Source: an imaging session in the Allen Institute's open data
# Inhibitory cells in visual cortex quieten when a running mouse stops, with or without a reward

Each time this mouse spotted a changed picture, she braked, drank her reward and ran on. For about one second of that pause, activity fell in nearly nine of every ten inhibitory neurons recorded in her primary visual cortex. It looks like a reward signal. But halfway through the hour she gave up the task and kept running, and her unrewarded stops then lowered inhibitory activity nearly as far.

Beneath this shared dependence on movement, the cells differed by depth. Those near the surface tended to grow more active when a picture was withheld, and they swelled together over tens of seconds. Those about 200 µm down followed the running wheel more closely than they followed the pictures. Every measurement here comes from one session in one mouse.

## The cells and the experiment

Other work has established that cortical inhibition comes from several families of cells. Parvalbumin (PV) cells inhibit the bodies of excitatory neurons, and somatostatin (SST) cells inhibit their dendrites. Cells containing vasoactive intestinal peptide (VIP) mainly inhibit other inhibitory cells, especially SST cells. Layer 1, at the surface, has its own types, including neurogliaform cells. VIP and layer 1 types are concentrated near the top of the cortex, while PV and SST cells become more common further down.

In this adult female, the calcium indicator jGCaMP8s was targeted to all inhibitory families at once. The recording follows 438 cell bodies in a column 400 µm wide, at eight depths from 26 to 306 µm, about eleven times a second. That runs from layer 1 through layers 2 and 3. The cells carry no family labels, so every assignment to a type below is a guess. Activity is given in SD, the standard deviation of each cell's own fluctuations.

A natural picture flashed for a quarter of a second every three quarters of a second, and the mouse earned water by licking when it changed. Occasionally a flash was omitted. By the protocol, this session introduces eight new pictures to a mouse trained on a different set. Five minutes of blank grey screen came before and after the hour-long task, and a short film ended the session.

In the first 26 minutes she reported 88 of 102 changes and licked at only 10% of repeats. She even braked at ordinary repeats, from 37 to 26 cm/s on average. In the last 26 minutes she reported 3 of 152 changes and barely braked at the flashes, although she still averaged 21 cm/s.

## Movement sets the level of inhibitory activity

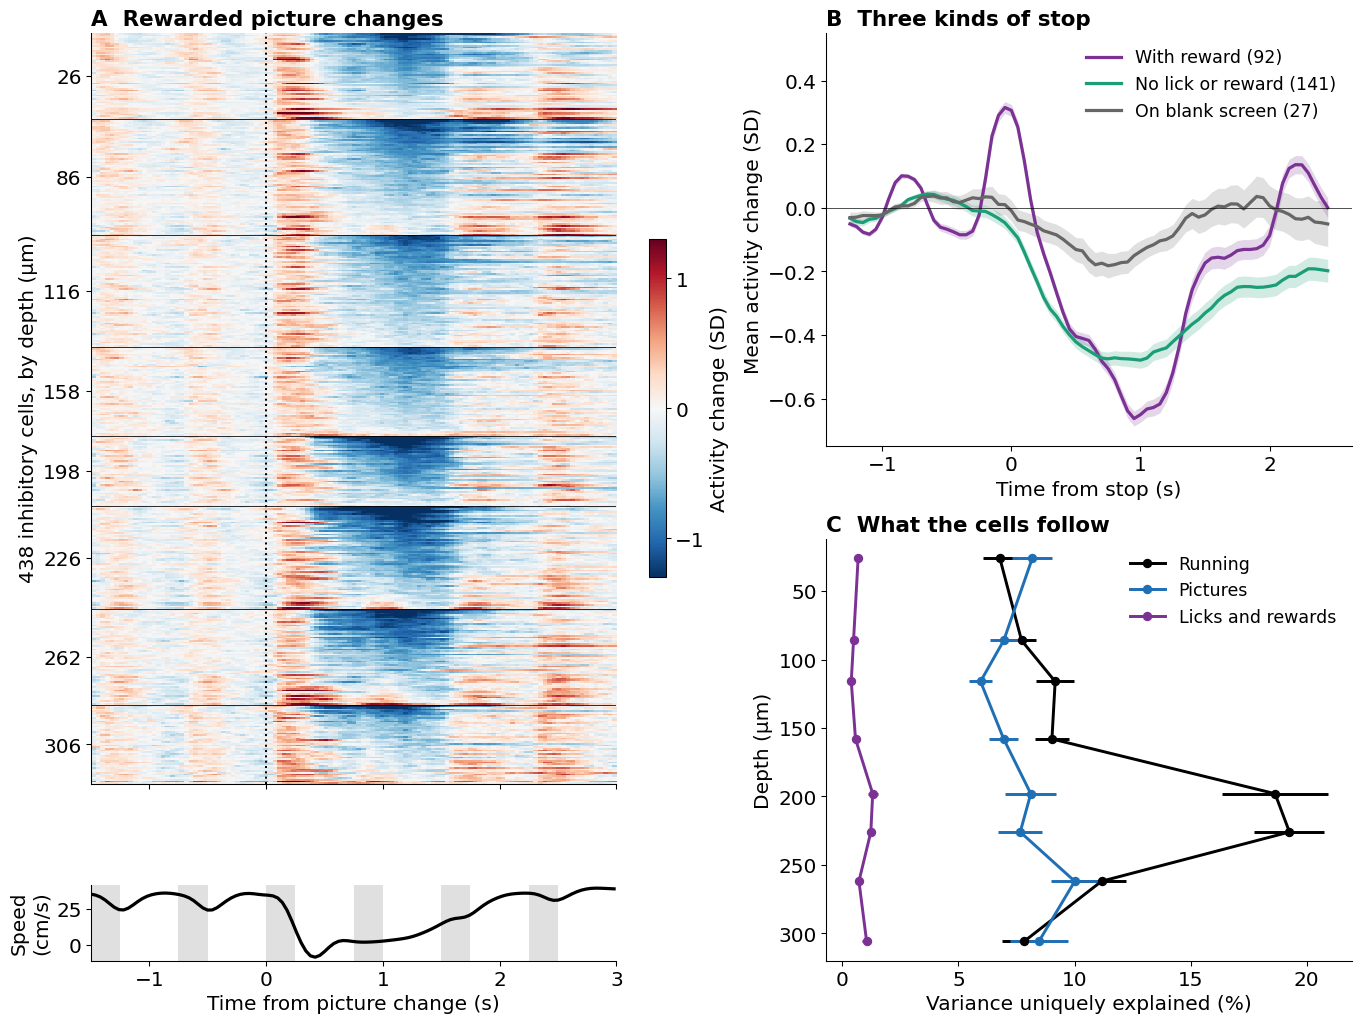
*A: every cell around 88 rewarded changes, with running speed below and pictures in grey. B: the population around three kinds of stop. C: the share of each cell's activity that only one factor can predict, averaged by depth.*

**1. Stopping lowers activity in almost the whole inhibitory population.** A changed picture first excited the cells. Then, as the mouse stood and drank, 386 of 438 cells fell significantly and only four rose. The fall averaged 0.55 SD, or 9% of fluorescence in the median cell. It was deepest about 1.2 seconds after the change, was past half its depth from about 0.7 to 1.7 seconds, and occurred on all 88 trials. Changes that she later ignored produced no fall at all.

Water was not needed. Timed from the stop itself, the population dropped by 0.45 SD at 92 rewarded stops and by 0.43 SD at 141 stops with no lick or reward, nearly all made after she stopped working steadily. The cells' relation to speed in the idle half of the session predicted about nine tenths of the fall after rewards. The stops were not all alike, however. The rewarded dip was sharper and about a third deeper at its lowest point, and the cells that fell most in one kind were only partly those that fell most in the other (correlation about 0.5). Briefer stops in which she licked but got no water lowered activity by only 0.16 SD.

The brain does shift when a mouse brakes, but that is an unlikely cause. Cells drifting into focus and cells drifting out of it both dimmed, whereas a vertical shift should have brightened one group. With all the glow of the surrounding fibres subtracted, 72% of cells still fell.

VIP cells across the cortex are activated by reward in mice learning an auditory task, although more slowly in visual cortex than elsewhere (Szadai and colleagues, 2022, eLife). Here only five cells were elevated between a quarter of a second and one second after the water. About a fifth were elevated two to three seconds after it, but by then she was running faster than before, so a slow reward response is hard to separate from movement.

The likely mechanism of the fall is the withdrawal of an excitatory drive that accompanies running and reaches all the main inhibitory families. Running is known to raise the activity of VIP, SST and PV cells alike during visual stimulation (Pakan and colleagues, 2016, eLife).

**2. The tightest coupling to running lies in a band about 200 µm down.** For the average cell, running uniquely accounted for 11% of the variance in task activity, the pictures for 8%, and licks and rewards for under 1%. Running's share comes mostly from the idle half, because while she worked, stops, changes and licks came together and could hardly be told apart. At 198 and 226 µm the share for running rose to 19%, against 7 to 11% at every other depth. In that band 43 of 101 cells owed more than a fifth of their variance to running, compared with 22 of 337 elsewhere. The share for pictures was no higher in the band, so a cleaner signal does not explain it. A plausible guess is that these are PV or SST cells that pool the activity of nearby excitatory neurons and so inherit their dependence on running.

Whether she ran mattered more than how fast. Late in the session, going from standing to a modest 10 to 20 cm/s raised the population by about 0.55 SD during pictures, 0.85 SD during the film and 0.45 SD on the blank screen. Speeding up to more than 40 cm/s added about 0.2 SD during pictures and nothing otherwise. Stops also had less effect on a blank screen. They lowered activity by about 0.2 SD after the task, and hardly at all before it, when most of them involved licking. Running therefore probably acts together with visual drive and arousal.

## Many surface cells rise when the pictures pause

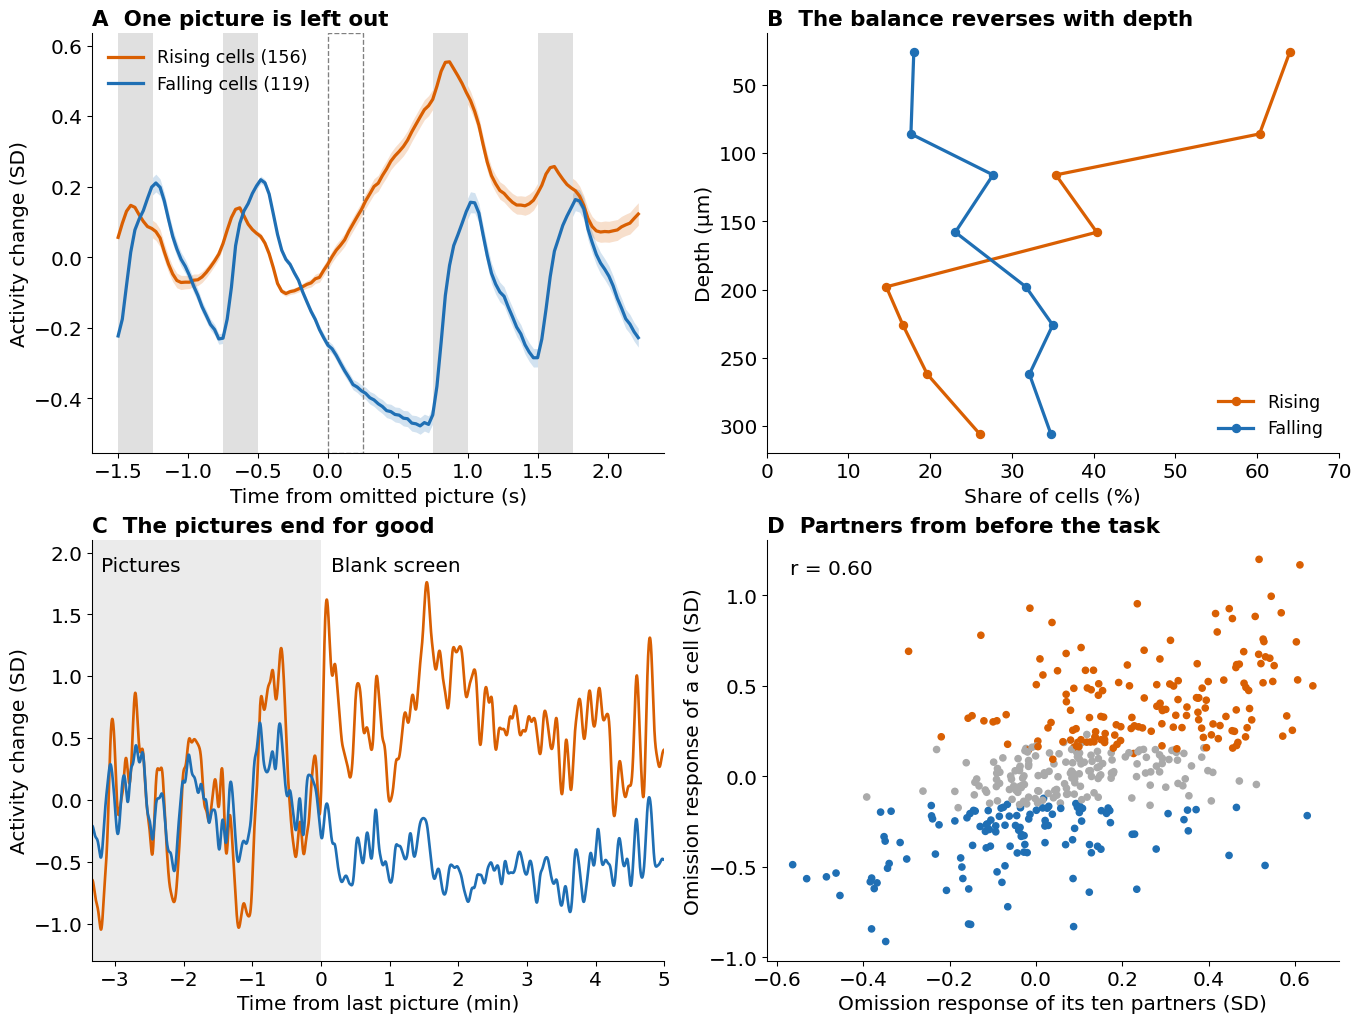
*A: cells that rise or fall when a picture is omitted (dashed outline). B: their share at each depth. C: the same cells when the task ends. D: each cell's omission response against that of the cells it fluctuated with before the task.*

**3. A missing picture raises most superficial cells but few deep ones.** Across 164 omissions, 156 cells (36%) rose and 119 (27%) fell. At 26 and 86 µm, 62% rose and 18% fell. From 198 µm down, only 19% rose and 33% fell. The two groups also took turns during ordinary flashes. Rising cells peaked 0.11 seconds after a picture appeared and declined while it was still on. Falling cells kept building until 0.26 seconds, just as it disappeared, and an omission let that response go on fading.

This much rising activity is unexpected with new pictures. In the same task, identified VIP cells ramped up during omissions of familiar pictures but showed little omission activity with novel ones (Garrett and colleagues, 2020, eLife). Here the ramp was present at the very first omission, 11 seconds into the task, and averaged 0.33 SD over the first ten. It showed no trend over the hour. It was 0.47 SD while the mouse worked and 0.39 SD after she quit, and it persisted at 0.23 SD when she stood still. The rising group may include layer 1 types that a study of VIP cells would miss, or this more sensitive indicator may reveal weaker ramps. Without a familiar session for comparison, it remains possible that novelty did reduce them.

**4. The omission ramp looks like recovery from the last picture more than surprise.** Rising cells began to climb about 0.3 seconds before the missing picture was due. The climb steepened to about 0.6 SD per second and stayed steady, with no burst after the picture failed to come. A cell's course during ordinary gaps predicted its omission response (correlation 0.87 across all cells, 0.5 among the rising ones). The omission mainly gave that climb more time.

The end of the task provided a much longer omission. At matched running speeds, 90% of rising cells were more active on the final blank screen than during the preceding pictures, by 0.84 SD on average. They were still 0.80 SD higher in its last two minutes, long after any particular flash could have been expected, and they dropped again during the film. Falling cells settled 0.40 SD lower on the blank screen. Across all cells, the omission response predicted the preference for a blank screen with a correlation of 0.64. The same ordering held for the blank screen before the task (0.54), although the rising cells' advantage there was only 0.20 SD, and surface cells as a whole did not prefer it to the first pictures.

The simplest mechanism is that pictures recruit the falling cells, which inhibit the rising cells, and that a blank screen releases them. This fits the mutual inhibition and opposite contrast preferences of SST and VIP cells (Millman and colleagues, 2020, eLife). It also agrees with experiments using irregular timing in passive mice, which attributed such ramps to relaxation after a stimulus (Huang and colleagues, 2026, Science Advances). The rhythm never varied here, so some contribution from expectation cannot be excluded.

**5. The groups were visible before the first picture appeared.** On the opening blank screen, with the effect of running set aside, each cell had partners at other depths whose spontaneous fluctuations resembled its own. The later omission responses of its ten closest partners predicted its own with a correlation of 0.60, where chance rarely exceeded 0.20. The whole pattern of which cells fluctuated together carried over into the task (0.66). It said little about which pictures two cells would both prefer (0.12).

Spontaneous activity therefore reflected the kind of role a cell played much more than what it liked to see. Cell type is the likely reason, since molecularly identified inhibitory cells correlate most with their own type (Bugeon and colleagues, 2022, Nature). One result argues against a pure seesaw between the groups. On the blank screen their average activities rose and fell together (0.53), so any mutual inhibition operates on top of a stronger common drive.

## The signal for change outlasts the mouse's interest

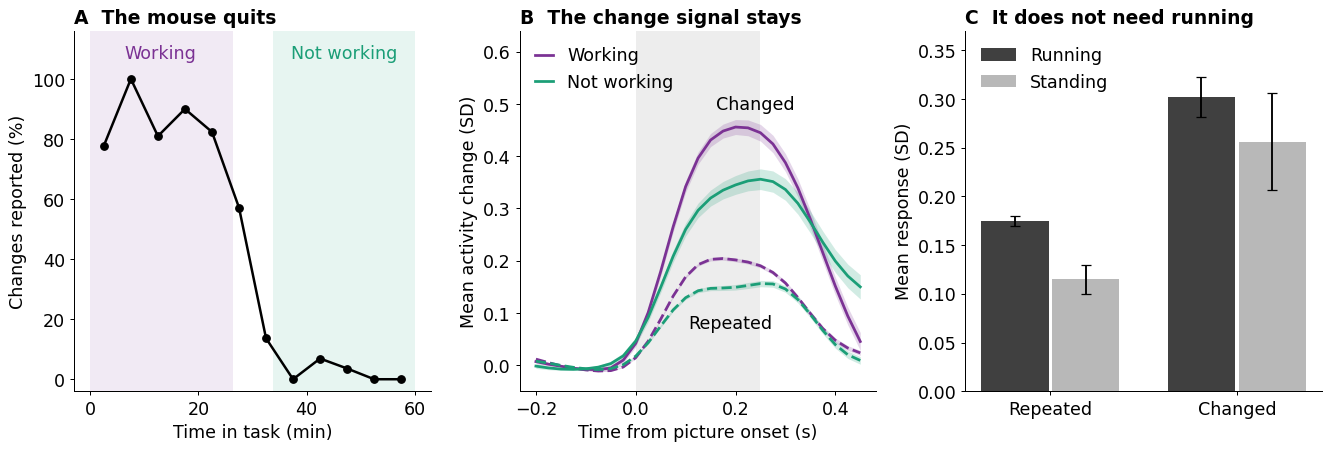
*A: performance over the hour. B: population responses to changed pictures (solid) and repeated ones (dashed). C: responses during steady running and steady standing, after the mouse had quit.*

**6. Changed pictures recruit about twice the inhibitory activity of repeats, whether or not the mouse acts on them.** Half the cells responded significantly more to a change than to the flash before it, and just one responded less. With all surrounding glow subtracted, the excess remained in about a third of cells, and in 20 to 40% at every depth. It was gone by the next flash.

The population response to a change was 2.2 times that to a repeat while she worked and 2.1 times after she quit. Both responses shrank by about a fifth, which could reflect lost interest, slower running or drifting focus. Single flashes could be recognised as changes or repeats from the cells' activity 94% of the time while she worked and 78% afterwards. The signal had become less reliable, but it was still plain when she was ignoring 98% of changes. Her failure probably arose mostly beyond this circuit, perhaps because she was no longer thirsty.

The excess did not need running either. Steady standing lowered the response to a repeat from 0.17 to 0.11 SD, and the response to a change from 0.30 to about 0.26 SD, although only 21 changes met a standing mouse. A change thus added about the same amount in both states. A likely mechanism is adaptation of the excitatory inputs specific to each picture, so that a change engages rested inputs.

A slower decline may mark the pictures losing their novelty. In the deeper cells, where focus was stable, the response to repeats fell from 0.28 SD in the first four minutes to 0.18 SD after the tenth, at the same running speed. It then stayed there, even when she quit.

Few cells were indifferent to the screen. Compared with an omitted flash, a repeated picture excited half the cells and suppressed 12%, or 35% and 20% with all surrounding glow subtracted. It excited very few of the rising cells, whose early peak was mostly the end of their climb. Tuning was broad: in strongly driven cells, the worst picture still evoked 41% of the response to the best. Even so, the population identified which of the eight pictures had just been switched in 90% of the time. Only two cells showed no detectable relation to any picture, change or omission, or about twenty with the glow subtracted.

## A slow swell in the upper layers

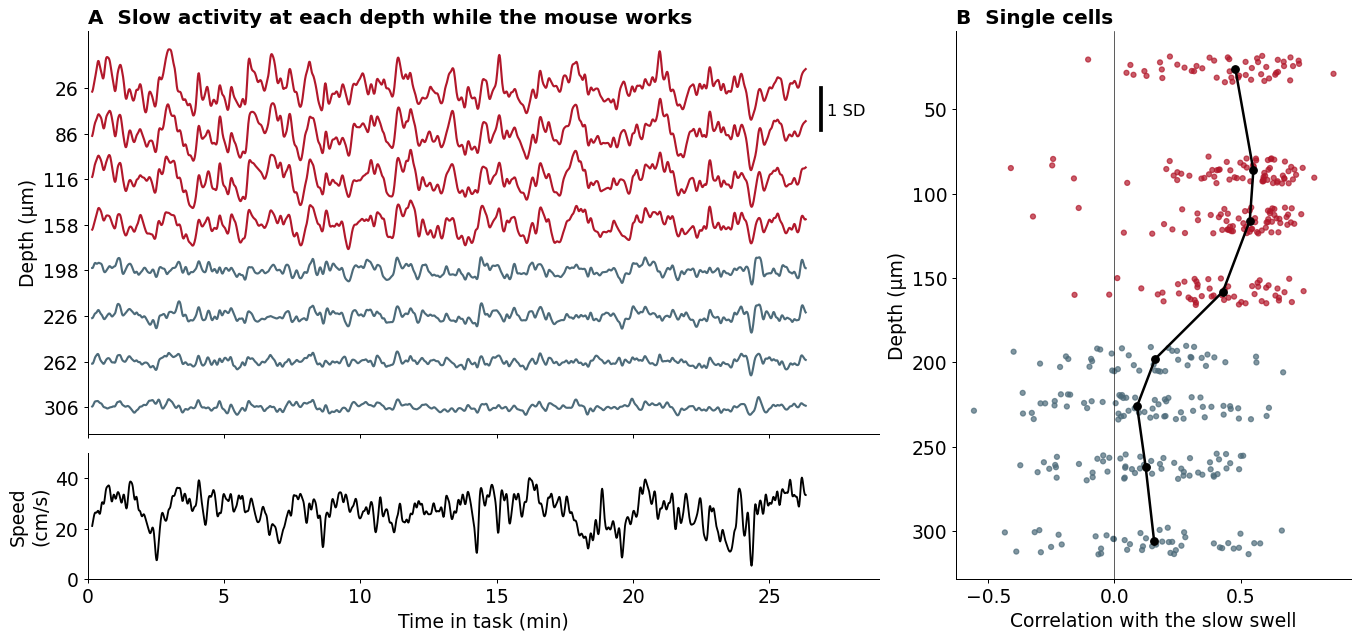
*A: average slow activity at each depth while the mouse worked, with running speed below. B: how closely each cell followed the swell measured in other superficial planes; the line joins the medians.*

**7. Superficial cells share a slow signal that running does not explain.** While the mouse worked, cells in the top 160 µm rose and fell together over tens of seconds. There were 13 large, irregularly spaced swells in 26 minutes, typically 25 seconds wide. Of 235 upper cells, 121 followed this signal with a correlation above 0.5, compared with 12 of 203 deeper cells. The deeper population as a whole echoed it (correlation 0.6), but its slow fluctuations were a third of the size.

The swell was unrelated to speed during this period (correlation 0.04) and only weakly related to a lull in licking (about 0.2). Speed, licks and rewards together could not predict it, and her rate of false alarms changed little with it. After she quit and began alternating between running and resting, slow activity in the same cells did follow speed (0.55).

Part of the swell was visual. Each picture typically repeated for about ten seconds, and the upper cells sat 0.4 SD higher during their best picture than during their worst. Which picture was showing predicted about 15% of the swell's variance while she worked, and the shared signal remained when that part was set aside.

The sharp boundary needs caution, because it falls where the microscope divides its planes into an upper and a lower set, and only the upper set drifted much in focus. But the swell itself is unlikely to be a fault of that set. The fibres between the cells carried it at all eight depths, and cells drifting into and out of focus followed it alike.

The best guess is that the rest of the swell is arousal, delivered by acetylcholine or noradrenaline to the VIP and layer 1 cells known to be sensitive to them. Arousal and running usually vary together, and a mouse that runs nearly all the time may expose the difference. No pupil or eye measurements were available to test this.

## What the circuit appears to do

In this column, inhibition follows at least three things at once. Starting and stopping raise and lower nearly all of it within a second, especially while there is something to see. The presence of a picture shifts activity from a mostly superficial group to one spread through the column, with an extra pulse when the picture changes. A slower signal, partly set by which picture is showing, moves the upper cells much more than the deep ones.

Excitatory neurons were not recorded, so their side of this is unknown. The second of low inhibitory activity at each reward could free them to respond and to strengthen their connections. It could equally mean that they have quietened too, and that inhibition is keeping pace.

